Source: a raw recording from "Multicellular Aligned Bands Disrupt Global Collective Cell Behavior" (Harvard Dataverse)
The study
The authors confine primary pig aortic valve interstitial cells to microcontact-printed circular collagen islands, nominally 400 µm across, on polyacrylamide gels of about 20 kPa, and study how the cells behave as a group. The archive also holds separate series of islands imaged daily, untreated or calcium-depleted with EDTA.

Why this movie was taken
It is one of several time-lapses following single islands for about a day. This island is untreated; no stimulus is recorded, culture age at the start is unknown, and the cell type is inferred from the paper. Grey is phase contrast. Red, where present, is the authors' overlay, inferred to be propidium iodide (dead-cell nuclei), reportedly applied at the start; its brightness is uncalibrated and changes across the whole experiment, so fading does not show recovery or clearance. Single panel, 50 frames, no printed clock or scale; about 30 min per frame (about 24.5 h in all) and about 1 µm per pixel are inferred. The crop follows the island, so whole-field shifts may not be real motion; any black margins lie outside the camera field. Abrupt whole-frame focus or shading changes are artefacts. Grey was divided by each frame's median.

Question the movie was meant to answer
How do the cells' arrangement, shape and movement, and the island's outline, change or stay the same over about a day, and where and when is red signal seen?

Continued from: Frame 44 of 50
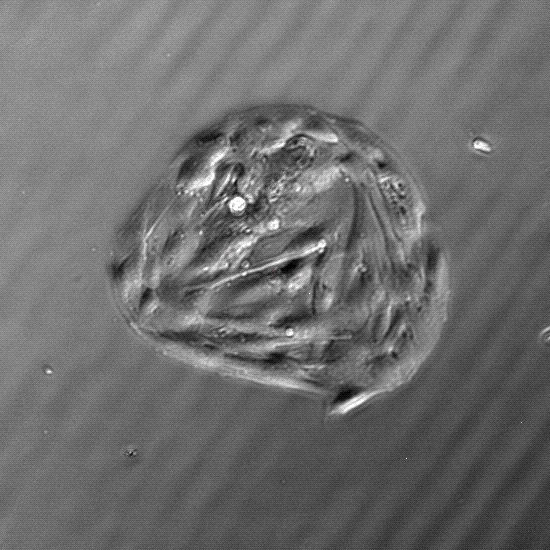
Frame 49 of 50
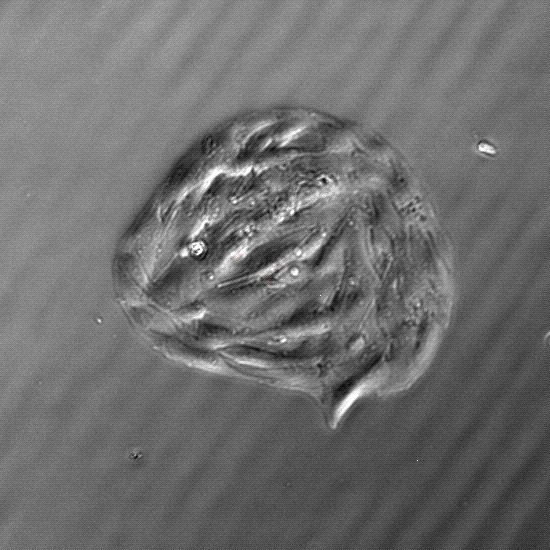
The island is restoring its order and outline, with tension still carried to an outward anchor. The cell outside the lower margin rejoins the group. Within an hour its body refills the thread out to the old tip and a thin web fills the angle beside it, making a pointed tab with a concave flank, so the anchor it had drawn back from bears load again. The right-rim notch smooths out. Inside, the cord thins and loses roughly a third of its length, suggesting released tension. Spindle cells line up over the lens-shaped area, now more likely covered than open, and disordered upper-left cells join a long band.

The bright upper-left sphere is carried about 80 µm in two half-hour jumps of about 40 µm, rests between them and never divides; it is probably a loosely attached, dying cell. At the left pinch the two bodies separate, then flatten out of sight, still fitting daughters. Granular remnants near the top are reshuffled, not cleared. The barely visible propidium iodide marks near the cord and left of centre stay close to where the original dead nuclei were drifting, so they give no evidence of new deaths.

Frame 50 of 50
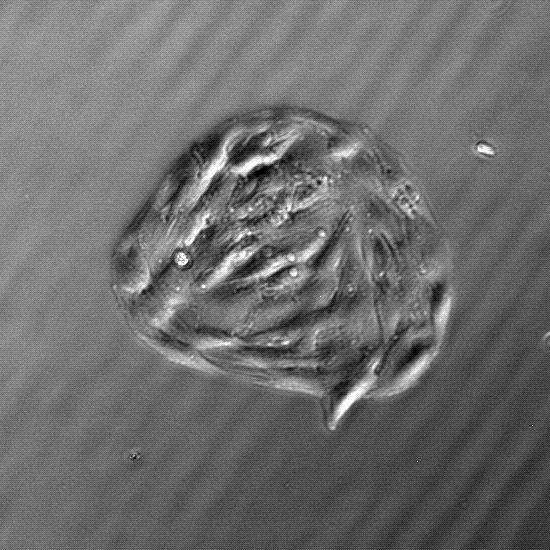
In the last half hour the sheet is still redistributing tension, and it ends the day crowded and active rather than settled. The long upper-left band that I described as restoring order splits into separate, plump ridges, so that alignment was short-lived. Cells also thicken along the lower-right rim, probably by contracting or bunching there. The central cord loses its thin end and becomes a broader spindle, suggesting further release of tension. A smooth area below it gains a sharper, bowed border, and could be a flat cell or another opening.

The tab's tip stays in place while the web beside it narrows, so its outer adhesion still bears load. The bright sphere shifts another 20 µm, undivided, still fitting a loosely attached, dying cell. Vesicles in the right-hand granular patch become more conspicuous, perhaps from vacuolation.

Across the day, the outline largely persisted while cells rearranged, probably divided and sometimes died. The faint propidium iodide marks that remain probably belong to nuclei dead from the start and cannot date those late deaths.

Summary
Valve interstitial cells probably pull on collagen through adhesions and on neighbours through junctions, so an island keeps its shape only while these forces balance. Here the outline largely persisted for about 24.5 h while spindle-cell bundles slid, split and realigned inside it. Dead nuclei, carried as passive tracers, showed local back-and-forth shear rather than whole-island rotation.

The outward tab collapsed at about 5.5 h and 17.5 h, each time as a cell beside its base rounded. A thin thread kept reaching the old tip, and cells refilled the tab from about 7.5 h and again by 19 h; the second time, a rounded cell became two lobes and one spread out along the thread. The tip adhesion therefore probably survived all day. A central gap was open by about 7.5 h and was partly covered from 10.5 h. It reopened around 14.5 h, reached roughly 90 µm at 16.5 h, and was apparently covered by 20 h. From about 6.5 h, cells repeatedly rounded, became pairs and flattened, probably dividing. Others blebbed or fragmented, probably dying. The island ended crowded and still remodelling.

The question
The movie answers it partly. Outline stability is clear: the island's width agrees within about 3% in frames 1 and 50, with departures at the tab (13, 36, 39, 49) and small rim changes. Cells stay mostly elongated and follow the rim while their bundles reorganise (5, 9, 28, 50). The central gap is well supported in 18 and 34–36, but its closure is not proven.

Propidium iodide marks four interior nuclei from frame 1, still visible at 18 and gone by 22 (10.5 h). Two other untreated islands lose their marks at about the same time and regain faint ones at frame 26, so the loss is experiment-wide. The two most persistent faint marks here lie close to where two of the original nuclei were drifting, so no new marked death is established, and late deaths may go unmarked. Distances rest on an inferred scale. One untreated island shows neither cause nor typical behaviour.

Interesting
1. The tab returns to the same tip after each collapse (frames 1, 13, 18, 36–39, 50), and a thread to that tip persists meanwhile. In other adherent cells, retraction fibres left during mitotic rounding guide daughters back to the mother's footprint [PMC7614879]. I am confident of the thread and of the cell rounding at each collapse, fairly confident that the second was a division, and unsure that the rounded cell made the thread. Labelled membranes and nuclei would test this; cutting the thread should stop the return.

2. The gap reopens in nearly the same central region and at a similar size (18, 34). This could mark poor collagen coating, weakened junctions or concentrated tension. I am moderately sure that it is a gap. Collagen imaging, labelled membranes and traction mapping would separate these; lowering myosin activity should reduce opening if tension drives it.

3. Bundles fan from a region near the earlier vesicle cluster and granular debris (18, 28, 36, 50). It could be an orientation defect; in epithelial monolayers, cell extrusion correlates with such defects [PMC10112887]. Alternatively, debris and dying cells could organise their neighbours. This is speculative. Orientation mapping across many islands with a live caspase reporter would show which comes first.

